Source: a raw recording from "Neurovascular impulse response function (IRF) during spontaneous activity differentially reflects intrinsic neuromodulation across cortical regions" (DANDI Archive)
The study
The authors image the dorsal cortex of awake, head-fixed mice at rest and ask whether the coupling between neuronal activity and blood changes depends on neuromodulators (norepinephrine, acetylcholine) and arousal.

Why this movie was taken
It is one of many resting recordings, not chosen for its content; no stimulus or drug is listed. Female Thy1-jRGECO1a mouse, windows over both hemispheres, anterior up (possibly rotated or mirrored). Left: population neuronal calcium (jRGECO1a). Middle: acetylcholine (GRAB-ACh). Right: total haemoglobin from reflected light (blood volume; dilating vessels brighten). All show the same field as change from each pixel's clip median: brighter is more, darker less; black is outside the mask. 54 s excerpt, 181 frames, 0.3 s apart; in the middle and right panels every second frame is interpolated. Pupil (recording median 47% of eye diameter) is about 68% at first, mostly 50-60% from about 10 to 36 s, then mostly 43-50%; whisking and body movement were also logged. Images are smoothed; single cells are not resolved. Fluorescence is corrected for haemoglobin absorption, but vessel artefacts can remain; motion and bleaching were not corrected for this clip. Scale unknown.

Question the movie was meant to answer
How do calcium, acetylcholine and blood volume vary across the cortex and relate to each other and to arousal during rest?

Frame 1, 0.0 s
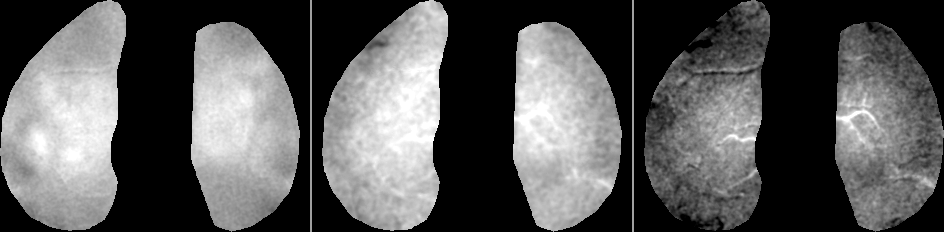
The dorsal cortex of an awake mouse links three players here: excitatory neurons, whose pooled calcium jRGECO1a reports; cholinergic axons, mostly from the basal forebrain, whose released acetylcholine binds the GRAB sensor; and pial and parenchymal vessels, whose volume total haemoglobin tracks. Normally, active neurons and their partners relax arteriolar muscle, so blood volume rises about a second or two later, while acetylcholine and norepinephrine shift with arousal and act on both neurons and vessels. The recording asks how tightly these signals stay coupled as arousal changes without a stimulus.

The mouse begins aroused, with its pupil at about 68% of eye diameter. Acetylcholine is high across most of both hemispheres, fitting a broad cholinergic drive; the thin branches within it match vessels and are probably residual haemoglobin artefact. Calcium is more regional: it is raised over central cortex, with two strong foci in one hemisphere, lateral and more medial, possibly somatosensory territory engaged by whisking or movement, beside a quieter posterolateral patch. Blood volume matches neither map. Branching vessels near the midline, probably pial arteries, are dilated, yet anterior and lateral tissue is low. Dilation may be just beginning upstream, or noradrenergic constriction may be holding tissue volume down; one frame cannot decide.

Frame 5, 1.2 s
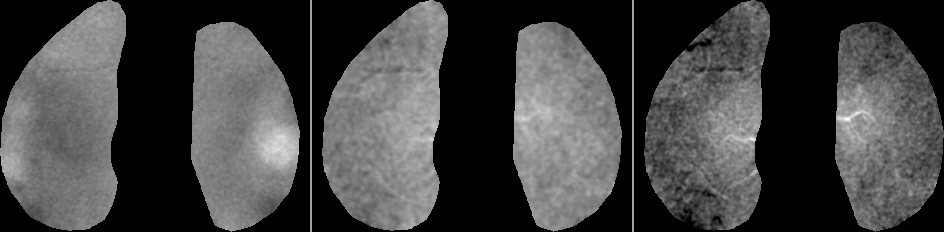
Excitatory activity shifts from medial to lateral cortex in under a second. The jRGECO1a signal is strongest over medial cortex in both hemispheres at 0.3 s, collapses by 0.6 s, then rises along both lateral margins, ending as a strong focus in one hemisphere while central cortex falls to a darker level. Such roughly mirrored, fast-changing patterns suggest population bursts shared through callosal or thalamic input. The accelerometer sits below its recording median here, so a large body movement is unlikely to have started the sequence.

Acetylcholine instead falls broadly in both hemispheres and does not follow the lateral shift, as expected if cholinergic drive is easing globally; sensor unbinding smooths its course.

Blood volume rises slightly across cortex until 0.6 s, then falls, and stays highest near the midline, about 1.4 uM above lateral cortex at 1.2 s. It is too early to expect a full response to the lateral burst. The anterior transverse vessel flips from bright to dark, suggesting brain motion, but the medial vessels dim gradually without flipping, so their dilation is more likely real.

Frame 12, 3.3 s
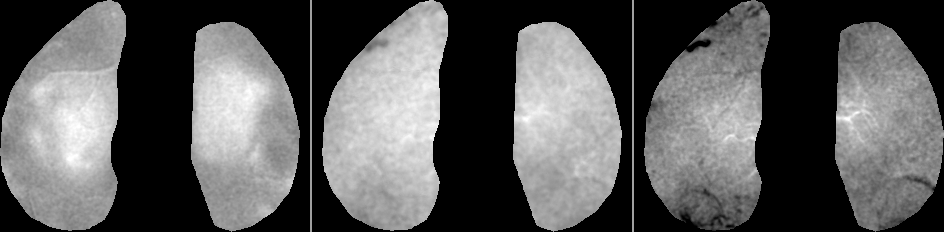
Excitatory activity returns to central and medial cortex of both hemispheres, in two bursts. The lateral jRGECO1a foci fade by 1.8 s, a brief central burst appears at 2.1 s and subsides by 2.4 s, then a stronger one builds at 3.0-3.3 s while frontal, posterior and some lateral cortex lag. The territory includes limb and trunk sensorimotor areas, yet the accelerometer stays at its floor while logged whisking is raised, so whisker or facial movement is the likelier partner. Vessel edges still shift from 2.4 s, so the brain probably moved slightly.

Acetylcholine is lowest at 2.4 s, just after the first burst, then rebounds across nearly the whole cortex by 3.0 s, so a brief central burst need not bring a cholinergic rise. A shared arousal or motor signal could drive the second rise; interpolation prevents saying which led.

Blood volume rises by about 1 uM in central tissue and around the medial vessels by 3.0 s, late enough to be a response to the 2.1 s burst. The earlier lateral burst leaves no clear matching lateral focus about two seconds later, hinting at weaker local coupling there, though motion could mask it.

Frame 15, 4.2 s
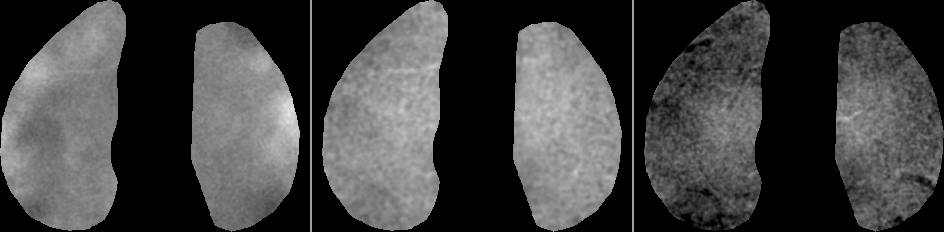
Excitatory activity again passes from medial to lateral cortex, repeating the order seen in the first second. The medial jRGECO1a burst halves by 3.6 s and is largely gone by 3.9 s; so quick a fall suggests firing stopped abruptly, perhaps through local inhibition. A strong focus appears along one lateral margin at 3.9 s, and as it fades, the opposite lateral cortex brightens at 4.2 s. This offset argues against a single synchronous input to both sides. Callosal relay or successive whisker or face-related inputs could explain it, though neither is shown.

Acetylcholine peaks at 3.6 s, just after the burst, then falls broadly by 4.2 s without following the lateral foci, consistent with a brief, shared cholinergic pulse.

Blood volume also drops, most clearly in anterior and lateral tissue, and medial vessels fade in one hemisphere while persisting in the other. Central cortex loses volume too, but at 4.2 s, 0.9 s after its burst, it is still about 1 uM fuller than lateral cortex. Local dilation riding on a broader constriction, possibly noradrenergic, would leave this pattern; so broad and fast a drop may also include motion.

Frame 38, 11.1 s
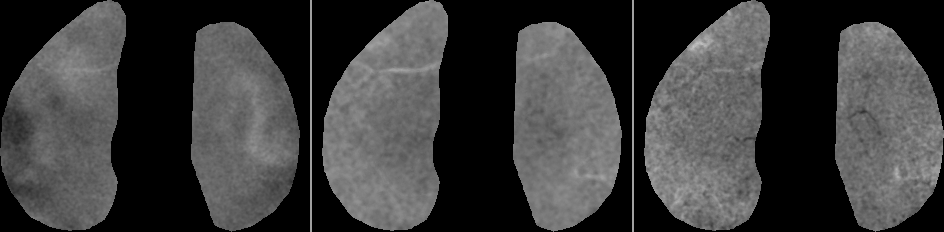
The cortex moves from strong central bursts toward a phase dominated by brief lateral foci, as the pupil narrows from its early wide diameter toward 55-60%. The jRGECO1a signal is strong over medial cortex in both hemispheres at 4.5 s, as strong as at 3.3 s, and again at 5.1-5.4 s; it is posterolateral at 6.6 s and along both lateral margins at 8.7 s. By 11.1 s calcium is low, leaving a curved band in one lateral cortex and a suppressed lateral patch opposite, probably neighbouring sensory areas in different states.

Acetylcholine falls across the 4.5 s burst, surges globally with the 5.4 s burst and is only moderately raised at 8.7 s, so cholinergic drive does not scale with every burst.

Blood volume surges at 5.4 s, about 0.9 s after the 4.5 s burst and strongest centrally, then drops broadly by 6.6 s and recovers by 8.7 s. Constriction may contribute to the drop, but body movement rises from 6 s, so motion or pressure probably does too. Later, the medial vessels turn dark while lateral tissue is fuller than central cortex, reversing the opening pattern as central firing wanes.

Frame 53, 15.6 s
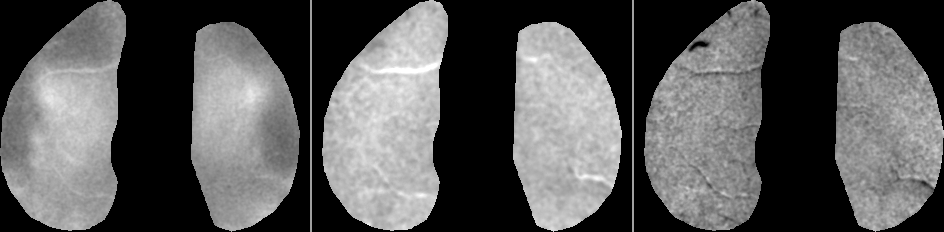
The cortex swings from a lateral to a central pattern of activity, and acetylcholine swings with it. At 12.0 s excitatory neurons fire strongly in one lateral cortex only, and 0.3 s later the opposite lateral cortex fires while the first is silenced, so the two sides alternate. By 13.2 s weaker bands of jRGECO1a signal lie along both lateral margins while medial cortex is suppressed and acetylcholine is low. By 14.1 s calcium rises across central cortex in both hemispheres. It fades through 15.0-15.3 s, leaving paired anterolateral foci, then strengthens again by 15.6 s with lateral and frontal cortex low.

Acetylcholine climbs broadly through this phase. Logged whisking rises from 14 s while body movement stays at its floor, so a whisking bout is a likely shared trigger; the transverse vessel's flip from dark to bright still warns of contamination.

Blood volume fills laterally on both sides by 13.2 s. Both lateral cortices had fired about a second earlier, which could contribute, but refilling began by 11.7 s, before those foci. It then rises broadly by 15.0 s. Its drop by 15.6 s, with paired bright and dark vessel edges, is probably largely motion.

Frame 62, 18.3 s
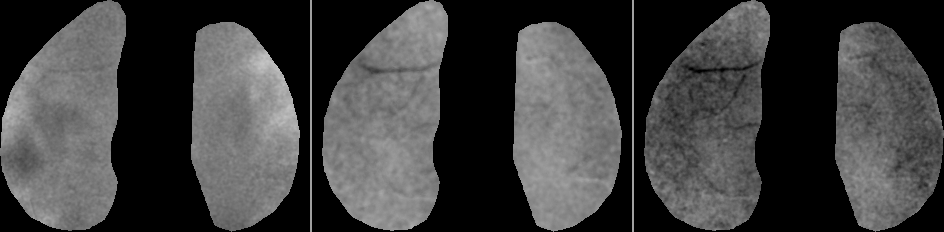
Excitatory activity renews its central burst, then passes from medial to lateral cortex, an order already seen twice. The jRGECO1a signal breaks into patches and weakens by 16.8 s, surges over central cortex in both hemispheres at 17.4 s and stays high to 18.0 s, and by 18.3 s has left the medial areas for both lateral margins, beside a quiet lateral patch in one hemisphere. Whisking is logged well above its median here while body movement stays at its floor, so recurring whisking bouts, or a circuit-wide sequence that accompanies them, fit better than limb or trunk movement.

Acetylcholine eases, rebounds with the 17.4 s burst, then falls broadly by 18.0 s while central calcium is still raised, so it again follows the shared event rather than the lateral foci.

Blood volume drops sharply between 17.4 and 18.0 s, most in anterior and lateral tissue, sparing posteromedial cortex. This comes about 2.4 s after the 15.6 s burst. Branching vessels darken without the paired bright edges seen at 16.8 s, so some real constriction, possibly noradrenergic, is plausible. The speed, and matching darkening of the transverse vessel in the acetylcholine signal, still allow motion. The bursts since 15.6 s have produced no sustained filling.

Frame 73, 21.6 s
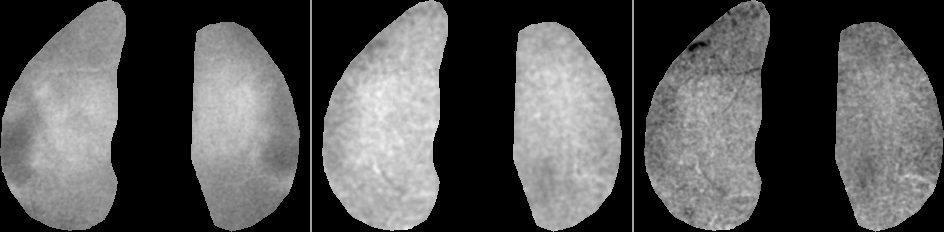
The cortex drops into a brief trough, then returns to central activity, cholinergic drive and fuller vessels, in a staggered order. The lateral jRGECO1a foci shrink by 18.9 s while central cortex goes quiet. Central firing returns at 19.5 s, when acetylcholine is still low, climbs through 20.1 s and becomes a strong bilateral burst at 20.7-21.0 s with posterolateral patches suppressed. It dips at 21.3 s and is partly restored at 21.6 s. Acetylcholine climbs steeply by 20.4 s and peaks at 21.6 s, with that second central rise. Whisking is high in this interval while body movement is not, so one facial bout may drive both.

Blood volume is lowest at 19.2 s, refills first in posterior and lateral tissue by 19.8 s, then broadly by 20.4 s. The 20.7 s peak cannot have caused this; easing noradrenergic constriction is plausible for the early posterior and lateral part, while central firing renewed at 19.5 s may have helped fill central tissue. Branching vessels stay dark for over a second, favouring real constriction over a momentary shift. The same vessels darken in the acetylcholine map, suggesting overcorrection for haemoglobin that may exaggerate its swing.

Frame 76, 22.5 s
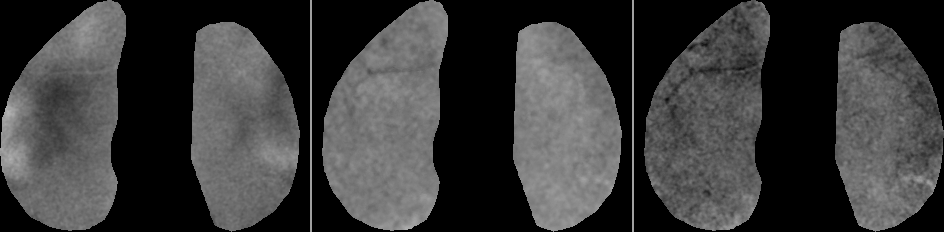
Excitatory activity leaves central cortex for the lateral margins a fourth time, and the suppressed zone can now be followed. In one hemisphere it begins at the lateral edge, shifts inward by 21.9 s and becomes a deep central trough by 22.5 s, while jRGECO1a rises behind it along the margin. The anterolateral focus peaks at 22.2 s and vanishes as more posterior lateral foci persist. This suggests that a wave of silence can move inward during the medial-to-lateral handoff, although samples 0.3 s apart could also join separate events into apparent travel. The opposite hemisphere also turns lateral, but with a different pattern, so the two sides are only loosely matched.

Acetylcholine falls across both hemispheres by 22.2 s along with central calcium, ignoring the lateral foci.

Blood volume falls too, most in anterior and lateral tissue, about 1.5 s after the 21.0 s calcium burst, when filling would normally be expected; central cortex keeps about 0.6 uM more than lateral cortex at 22.2 s. Constriction could be overriding local dilation, but the transverse vessel darkens in both haemoglobin and acetylcholine maps, so part of their shared fall may be artefact.

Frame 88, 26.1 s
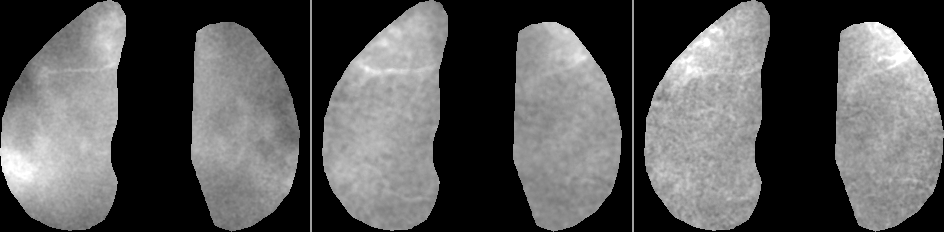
The cortex passes through a deep, roughly two-second lull, then vessels refill before central activity and cholinergic drive return. Excitatory firing wanes as the lateral jRGECO1a foci shrink by 23.7 s. Paired anterolateral foci flare at 24.3 s, then give way to more posterior lateral foci as central cortex falls to a trough by 24.9 s. The mouse is not still: the accelerometer rises to 16.2 mV against a median of 12.9 while whisking is low, so body movement without whisking does not bring central bursts. A bilateral central burst follows at 25.5 s; by 26.1 s a strong posterolateral focus has appeared in one hemisphere.

Acetylcholine is lowest at 24.0-24.6 s and recovers broadly by 26.1 s. Dark vessels in its map suggest that residual haemoglobin artefact exaggerates the swing.

Branching vessels darken most at 23.1-23.7 s, long enough to favour real constriction, and tissue begins refilling by 24.0 s, too early for the 25.5 s burst to have caused it. Easing noradrenergic constriction is plausible. The strong anterolateral filling at 25.5 s does match the paired foci in place and delay, a possible case of local coupling, though anterior tissue often swings most anyway.

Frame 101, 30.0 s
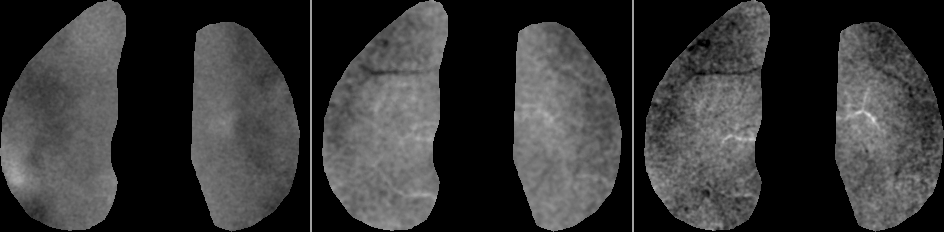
Central cortex fires its strongest burst so far, and this time blood volume rises in matching territory. A first central burst at 26.4 s comes with posterolateral jRGECO1a foci, much the stronger in one hemisphere, where the focus slides backward along the margin and shrinks. Central firing drops out at 27.0 s, returns by 27.6 s with a new lateral focus, stays high in both hemispheres for about 1.5 s, peaks at 28.8 s while lateral cortex is suppressed, and collapses by 29.4 s, leaving a broad trough with a weak posterolateral focus.

Acetylcholine rises with the 26.4 s burst, holds through the gap at 27.0 s, peaks near 28.2 s and falls broadly by 30.0 s, so it spans the pair of bursts as one aroused episode.

Central tissue is already full at 27.0 s, soon after the first burst. By 29.4 s, central tissue and branching medial vessels fill on both sides while anterior and lateral tissue empties, leaving central cortex about 2 uM fuller. This match in place and short delay suggests local arteriolar dilation against a broader, possibly noradrenergic constriction. One hemisphere's medial vessel was bright from about 27.3 s, probably a response to the earlier burst. By 30.0 s tissue filling fades, although vessels remain bright.

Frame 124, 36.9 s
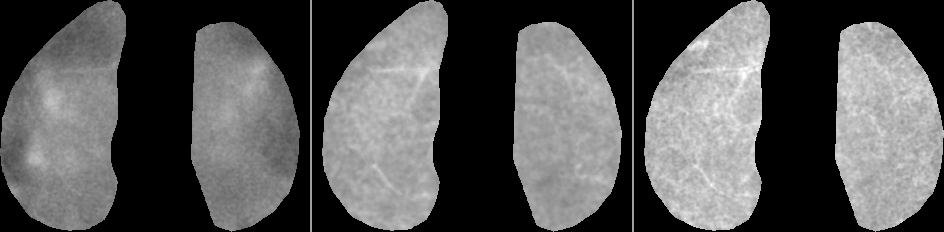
Vessels stay comparatively full for several seconds as arousal eases, after one last broad emptying. By 31.2 s the medial filling that followed the 28.8 s burst has gone and haemoglobin is low across both hemispheres, with only a weak central rise in firing. By 31.8 s blood volume is raised broadly, including lateral tissue where jRGECO1a had been suppressed, so local activity alone cannot explain the refill; waning noradrenergic constriction is plausible.

Activity then alternates between the two lateral cortices: one hemisphere's focus dominates at 32.4 s, the opposite one fires strongly at 33.3 s while the first is silenced, and by 33.6 s both margins are active. Lateral tissue fills on both sides toward 34.5 s, a match in place and delay that suggests local coupling, though it then stays full over silent cortex.

Acetylcholine stays low from about 33.0 to 35.4 s while lateral blood volume is raised, so the two partly separate. By 36.9 s central calcium, acetylcholine and blood volume are all high, although the pupil is nearing its narrower phase. Logged whisking rises at the same time, so brief bouts may set cholinergic level better than pupil size does. Vessels bright in both the acetylcholine and haemoglobin maps mean part of this shared rise may be artefact.

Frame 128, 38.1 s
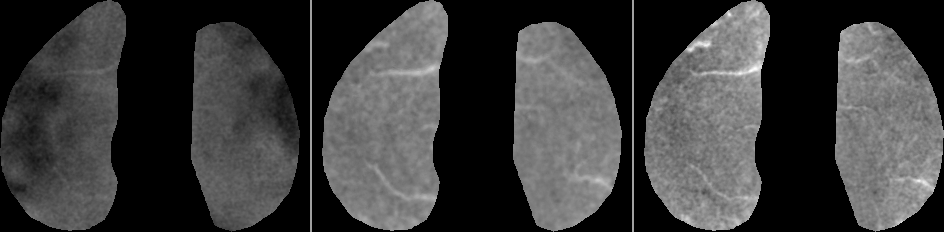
Excitatory neurons finish their central burst and fall almost silent across both hemispheres, after only a short lateral phase. Two jRGECO1a foci merge into a broad but modest central burst at 37.2 s, which collapses by 37.5 s. Activity then appears at the lateral margins, strongest in one hemisphere at 37.8 s; opposite, it shifts slightly inward from the edge. By 38.1 s that strong focus is gone and lateral cortex is deeply suppressed on both sides. Whisking is raised over these seconds although the pupil is near 50%, so a brief whisking bout remains the simplest trigger for the burst; a synchronized low-arousal rhythm cannot be excluded for the silence that follows.

Acetylcholine peaks near 37.2 s and eases across cortex, again ignoring the lateral focus.

Tissue blood volume also peaks near 37.2 s, too early to be a response to that burst, then declines. The medial branching vessel fades while the transverse vessel stays bright, so large vessels and tissue separate. Its trace in all three maps marks residual haemoglobin artefact or motion, so vessel brightness alone is weak evidence of dilation.

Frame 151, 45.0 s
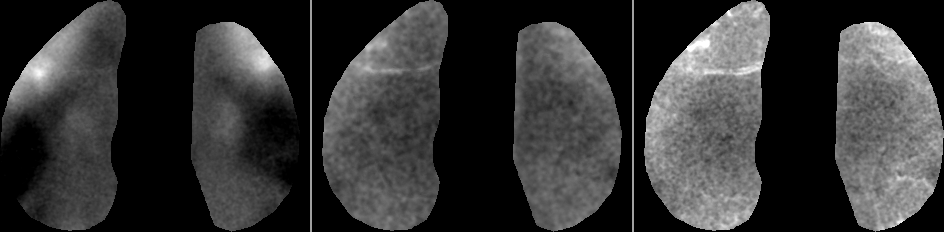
The cortex fires one more central burst, then settles into a low-acetylcholine phase broken by brief, intense lateral and anterolateral flashes. After one-sided lateral firing at 39.3 s, jRGECO1a rises over central cortex in both hemispheres at 39.6-40.2 s with the lateral margins suppressed. Central cortex then stays low while flashes come and go within one or two frames: one-sided lateral at 42.3 s, paired anterolateral foci at 43.5 s, strongly one-sided lateral at 44.7 s, and paired anterolateral foci again at 45.0 s above deep lateral silence. Mirrored and one-sided patterns can thus follow each other within 0.3 s. The paired foci probably lie in frontal motor or orofacial areas. Whisking is near its lowest while the accelerometer is raised, so chewing, grooming or small postural movements are possible drivers.

Acetylcholine rises with the central burst, peaks near 40.2 s, then falls to a low plateau by 42-43 s, lowest centrally, fitting the narrower pupil and little whisking.

Blood volume dips at 39.6 s and refills broadly by 40.2 s with acetylcholine. It then separates: anterior and lateral tissue stays full while central tissue empties, as central firing stays low. Filling over silent lateral cortex does not suit local coupling; easing noradrenergic constriction could contribute. The transverse vessel brightens along both edges for seconds, suggesting widening rather than simple displacement.

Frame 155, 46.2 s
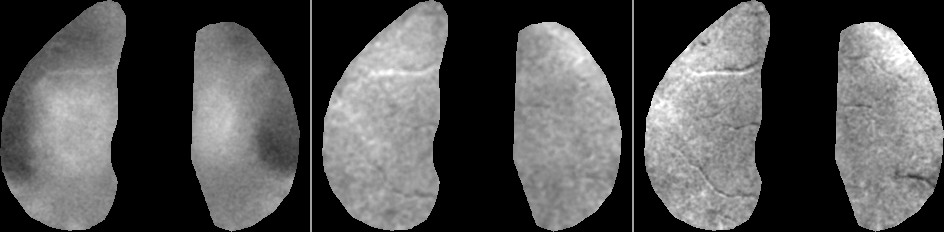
The cortex leaves its low-acetylcholine phase within a second, as central excitatory activity returns. Neurons in the paired anterolateral foci mostly fall silent within 0.3 s. Small mirrored troughs in jRGECO1a signal follow at 45.6 s, showing that the hemispheres are still linked, before a broad bilateral central burst appears at 45.9 s and strengthens by 46.2 s, with lateral margins still relatively low. A movement or brief arousal is a likely trigger, as the pupil begins to widen from its minimum.

Acetylcholine rises across both hemispheres between 45.6 and 46.2 s, as in many earlier central bursts; interpolation hides which led.

Anterolateral tissue stays full 1.2 s after its foci peaked, but it was already full before them, so this cannot be credited to local dilation. Central tissue fills modestly alongside the burst, too early to be a full response to it. Branching vessels flip from bright to dark while the transverse vessel gains paired bright and dark edges, so the brain probably shifted; their darkening is weak evidence of constriction, and motion may contribute to the shared rise.

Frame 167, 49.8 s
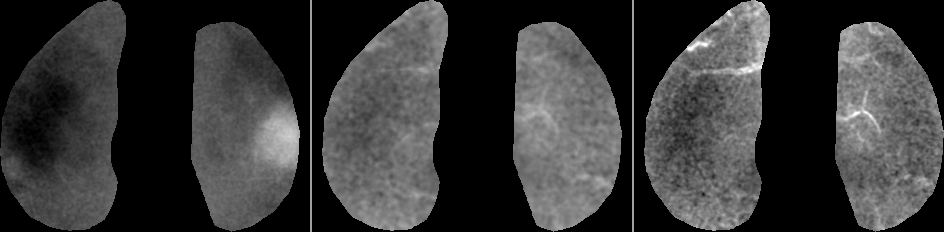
Central cortex fires one of the clip's strongest bursts and gives its best case yet for local neurovascular coupling. Excitatory jRGECO1a signal surges medially in both hemispheres at 47.4 s, collapses by 48.0 s, returns more weakly at 48.6 s, then yields to sharply one-sided activity. By 49.8 s one hemisphere holds a strong lateral focus while the other is deeply silent laterally, so callosal linkage does not keep them matched.

Medial branching vessels brighten by 47.4 s, about 1.5 s after central firing began, and stay bright through 49.2 s while the transverse vessel flips with probable motion. Surrounding central tissue fills too, most clearly in one hemisphere, as lateral tissue later empties. This supports the local arteriolar dilation proposed at 30.0 s, possibly against broader constriction.

Acetylcholine peaks near 47.4 s and falls broadly by 49.8 s, ignoring the lateral focus; its lingering medial patch follows the dilated vessels, so is probably haemoglobin artefact.

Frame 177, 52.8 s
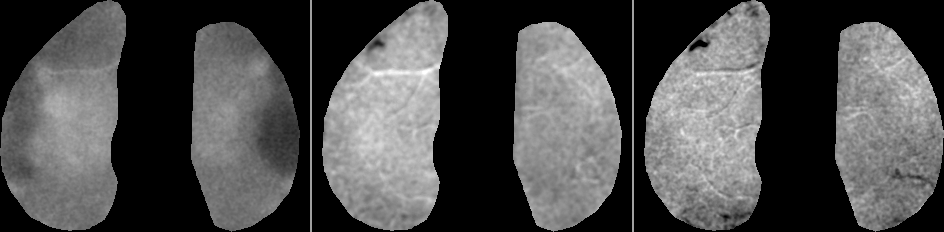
The cortex goes through a deep lull, then central firing, full vessels and cholinergic drive return in turn. The one-sided lateral focus becomes a band along the margin by 50.4 s. A patchy central jRGECO1a rise at 50.7 s then collapses into deep central and lateral silence by 51.3 s, sparing anterolateral edges. Central cortex fires briefly in both hemispheres at 51.6 s, then activity appears laterally in one hemisphere at 52.2 s and centrally in both by 52.8 s, while lateral cortex goes low. Whisking is back above its median by then.

Blood volume empties most in the hemisphere that was laterally silent at 49.8 s, suggesting lost local drive deepened a wider constriction. Lateral tissue starts refilling by 51.3 s and the whole cortex is full by 52.2 s, 0.6 s after the brief central burst. That burst may have helped, but filling that starts laterally and spreads this widely better fits easing noradrenergic constriction.

Acetylcholine bottoms around 51.0 s and becomes high by 52.8 s, after haemoglobin. Dark vessels shared by all maps at 51.3 s mean artefact inflates the trough. Such swings despite a narrower pupil show that it does not by itself mark a steady state.

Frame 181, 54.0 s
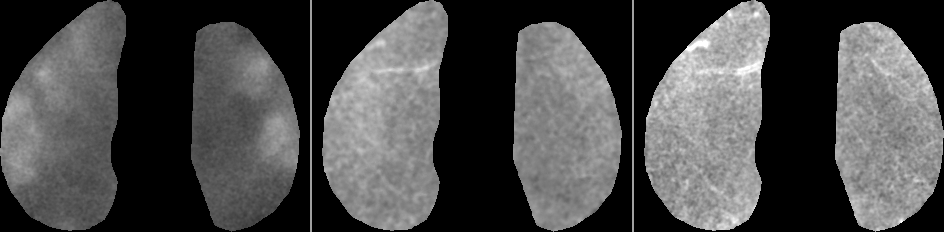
Excitatory activity again leaves central cortex for both lateral margins. The central burst weakens by 53.1 s, briefly returns at 53.4 s with bands near the anterolateral cortex on both sides, then collapses by 53.7 s. In one hemisphere, jRGECO1a signal rises at the lateral edge behind a shrinking trough, then spreads inward as a strong focus by 54.0 s, resembling the inward shift at 22.5 s although in the opposite hemisphere. Similar opposite foci suggest shared callosal or thalamic input.

Acetylcholine declines only gently from its 52.8 s level and is still raised at 54.0 s, so here the loss of central firing has not yet brought a clear cholinergic fall.

Blood volume drops by 53.4 s and recovers by 54.0 s. Both turns are very fast for vessel muscle, and an anterior vessel flips from dark to bright, so motion or pressure probably contributes. The refill is too widespread to assign to the 52.8 s burst and too early to be a response to the lateral foci. Haemoglobin turns down and up again while acetylcholine drifts slowly, so the two are not rigidly coupled.

